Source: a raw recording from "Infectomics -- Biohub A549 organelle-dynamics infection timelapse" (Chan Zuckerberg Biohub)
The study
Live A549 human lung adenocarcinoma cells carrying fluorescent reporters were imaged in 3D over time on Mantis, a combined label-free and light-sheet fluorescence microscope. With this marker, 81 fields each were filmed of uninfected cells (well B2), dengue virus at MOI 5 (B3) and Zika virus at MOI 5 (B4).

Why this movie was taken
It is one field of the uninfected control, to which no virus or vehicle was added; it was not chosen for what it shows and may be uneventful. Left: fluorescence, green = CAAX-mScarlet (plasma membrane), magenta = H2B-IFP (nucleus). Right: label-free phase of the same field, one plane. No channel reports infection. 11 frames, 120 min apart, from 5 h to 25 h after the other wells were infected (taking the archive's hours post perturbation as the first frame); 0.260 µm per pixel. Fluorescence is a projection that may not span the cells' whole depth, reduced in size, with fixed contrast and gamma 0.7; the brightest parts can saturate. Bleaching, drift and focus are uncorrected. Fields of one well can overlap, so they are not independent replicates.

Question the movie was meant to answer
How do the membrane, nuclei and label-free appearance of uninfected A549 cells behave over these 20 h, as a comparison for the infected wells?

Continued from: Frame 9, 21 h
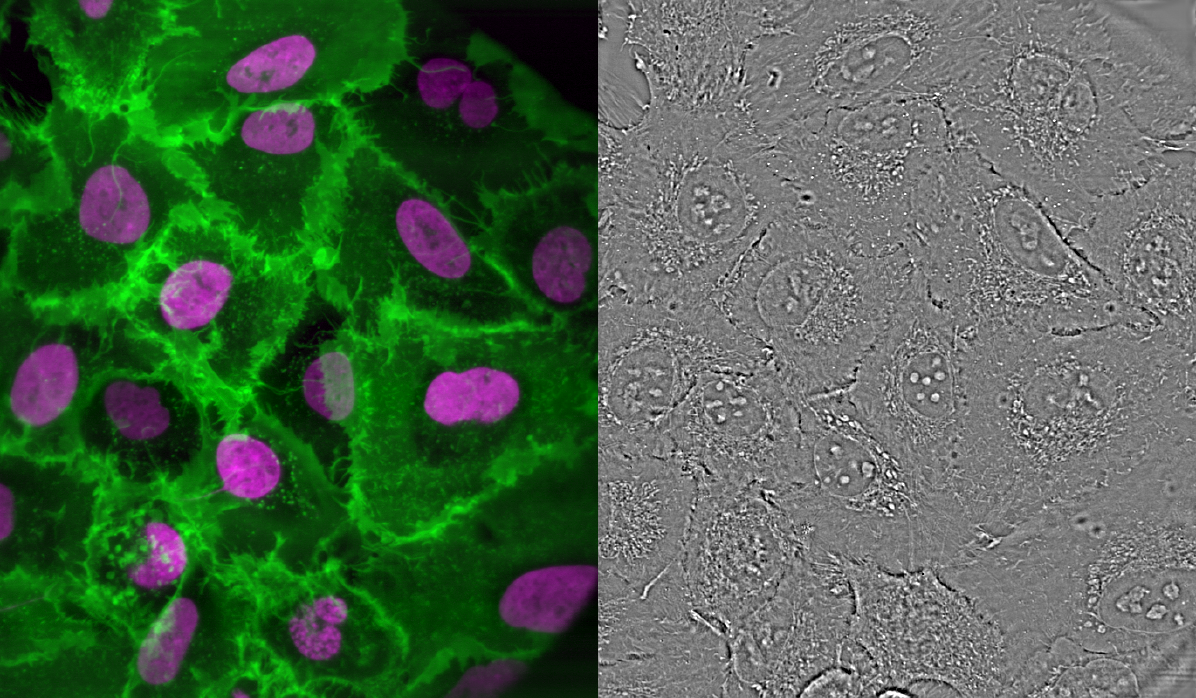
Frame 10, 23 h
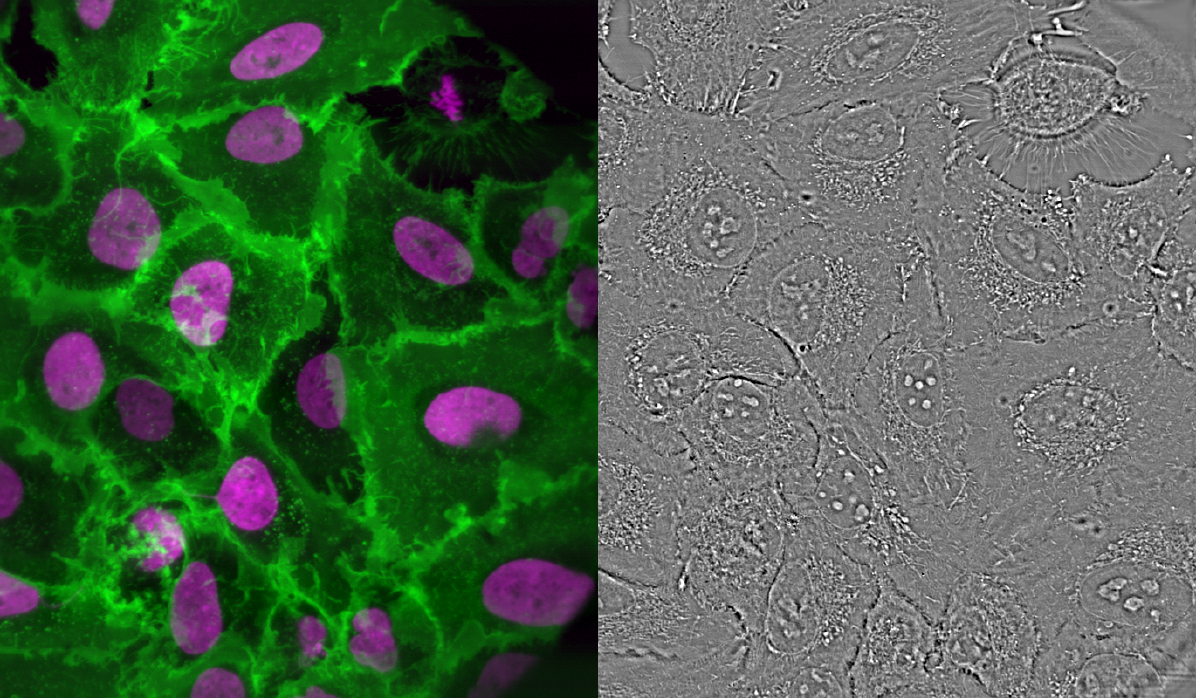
The binucleate upper-right cell has entered mitosis. Its two interphase nuclei are replaced by one compact, irregular plate of condensed H2B chromatin, and phase shows a rounded body with no visible nuclear outlines, held to the substrate by radiating retraction fibres. Other binucleate human cells often divide in a bipolar mitosis, probably by clustering extra centrosomes (PMC3208627); a shared spindle is likely here, at prometaphase or metaphase. Whether the chromosomes segregate normally is not yet visible.

The prophase cell near the lower edge has probably divided: its granular nucleus is replaced by two interphase nuclei with a border between their cells. One is much smaller and budded, the other lobed, so segregation may have been uneven, though part of the small one looks faint or hidden. Where the refractile domes stood, two further nuclei now cross the edge, as expected of a second division. At the right margin, one indented nucleus has become two, with small H2B buds near their facing ends, probably a third division with lagging chromatin.

The nucleus with the broken bridge remains pointed at its stub, and the opposing stub now enters view attached to another nucleus. In the lower-left cell, the CAAX-bright material has clustered over the nucleus. No fragmented chromatin indicates death.

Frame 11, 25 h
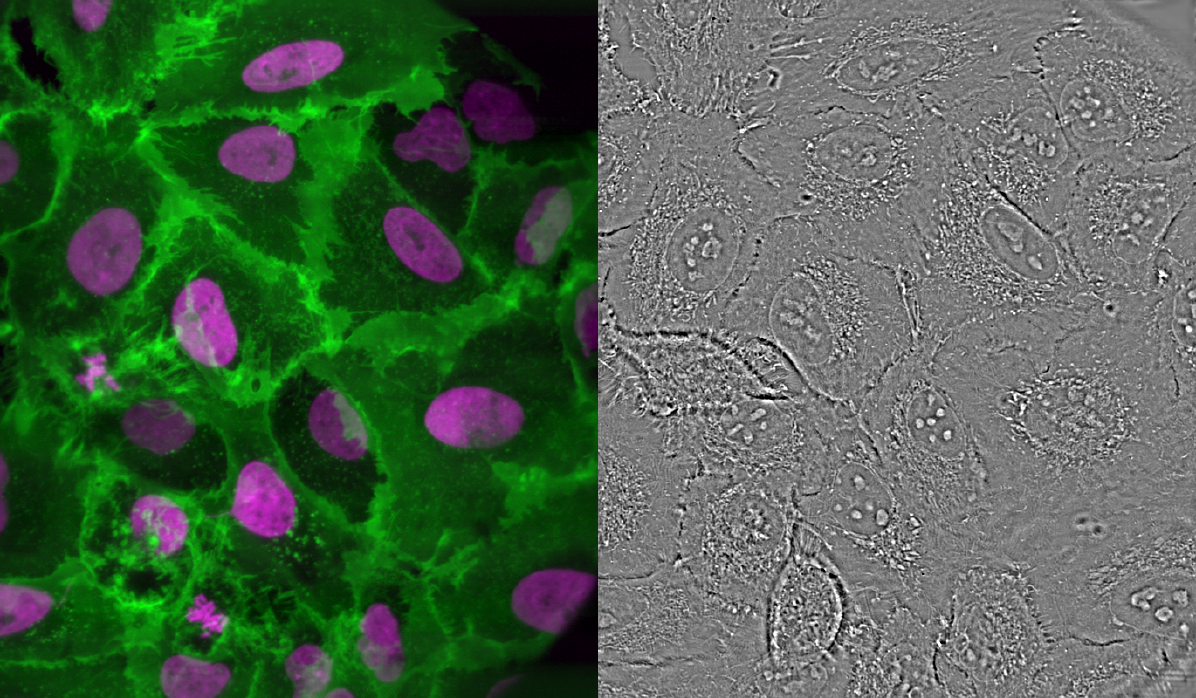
The binucleate cell has finished dividing: its single chromosome mass is gone, and two nuclei now lie in respread cells that phase separates by a border. Cytokinesis therefore probably gave two mononucleate daughters, as expected if both chromosome sets shared one spindle. One daughter nucleus is lobed, so even segregation is unproven.

Two more cells have entered mitosis, one left of centre and one near the lower edge. Their interphase nuclei have become irregular clusters of condensed H2B chromatin, probably at prometaphase, inside retracted, refractile bodies. The absence of obvious blebbing or scattered fragments argues against apoptosis.

The small lower daughter nucleus has roughly doubled in visible area and lost its buds, fitting post-mitotic growth, while its likely sister stays lobed. The stub of the broken bridge is only about 5 µm long, and the opposing stub on the lower-left nucleus has curled up, as relaxed, unattached chromatin might. The vesicle-rich cell lies between them but is probably not a partner. Its CAAX-bright bodies remain while its nucleus is rounder, with a small notch left. The probable sisters hold their spacing.

Uninfected cells here thus show migration, reversible nuclear deformation, internal membrane bodies, division and at least one probable chromatin bridge, without clear death.

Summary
Uninfected A549 cells behaved as a loose, motile epithelium: they crawled, pulled apart, overlapped and re-formed contacts, and divided. At 5 h the cells were spread but left open substrate between them. From 7 to 13 h the central cells crossed the gap, nuclei moving up to about 30 µm in two hours, trailing taut membrane tails, turning, and meeting again along CAAX-rich seams. By 15 h most of the open space had closed, though small gaps kept opening. Nuclei were notched, lobed and smoothed again throughout, probably under tension and crowding. Two cells probably divided unseen, one at the lower left between 5 and 7 h and one dim-nucleus cell between 9 and 11 h. The first left a probable chromatin bridge, visible from 11 h and broken by 19 h. Mitosis was clearest late: a prophase at 21 h became two nuclei by 23 h, an edge cell and a right-margin cell probably divided by 23 h, the binucleate cell was in mitosis at 23 h and was two cells by 25 h, and two others were then probably in prometaphase. No clear death was seen, apart from one H2B-positive fragment of unknown origin at 7 h.

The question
The movie answers the question partly. CAAX signal follows protrusions, retraction fibres and cell overlaps (5, 11, 15 h), and also marks internal bodies (21, 25 h). H2B nuclei are mostly interphase, variable in brightness, and reversibly deformed (5, 15, 21 h), with mitosis at 21, 23 and 25 h and a chromatin thread from 11 h. Phase shows nucleoli, perinuclear granules, and refractile retracted bodies during division. Lobed or budded nuclei, internal membrane bodies and rounding therefore cannot alone be read as infection. One field of a few tens of cells, sampled every two hours, cannot give rates of division or death, and no infected field is compared here. Events at edges or between frames may be missed.

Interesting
1. The probably binucleate cell formed one chromosome mass at 23 h and left two apparently mononucleate cells at 25 h. Merging on one spindle would yield daughters with extra chromosomes. I am fairly confident it divided, but not of its ploidy. Imaging every few minutes with a tubulin marker, plus DNA content or chromosome counting, would test this.

2. One lower-left cell accumulated CAAX-bright bodies while its nucleus became a crescent (21 h), then became rounder by 25 h although the bodies remained. Macropinosomes or swollen endosomes are plausible, and surface folds are not excluded; my confidence is moderate. Dextran uptake, Rab5 or LAMP1 labelling and full 3D stacks would distinguish them.

3. An H2B-positive thread ran from one nucleus from 11 h, reached about 40 µm at 17 h as the cell crawled away, and by 19 h was two opposed stubs, the second belonging to a lower-left nucleus. A chromatin bridge left by the probable division at 5-7 h, then broken, fits best; interphase bridges persist for hours and break under actomyosin force in other human cells (PMC7347108). I am fairly confident it is a bridge, less so of its origin and of how it broke. Frequent imaging with a BAF or lamin marker, and myosin inhibition, would test this.

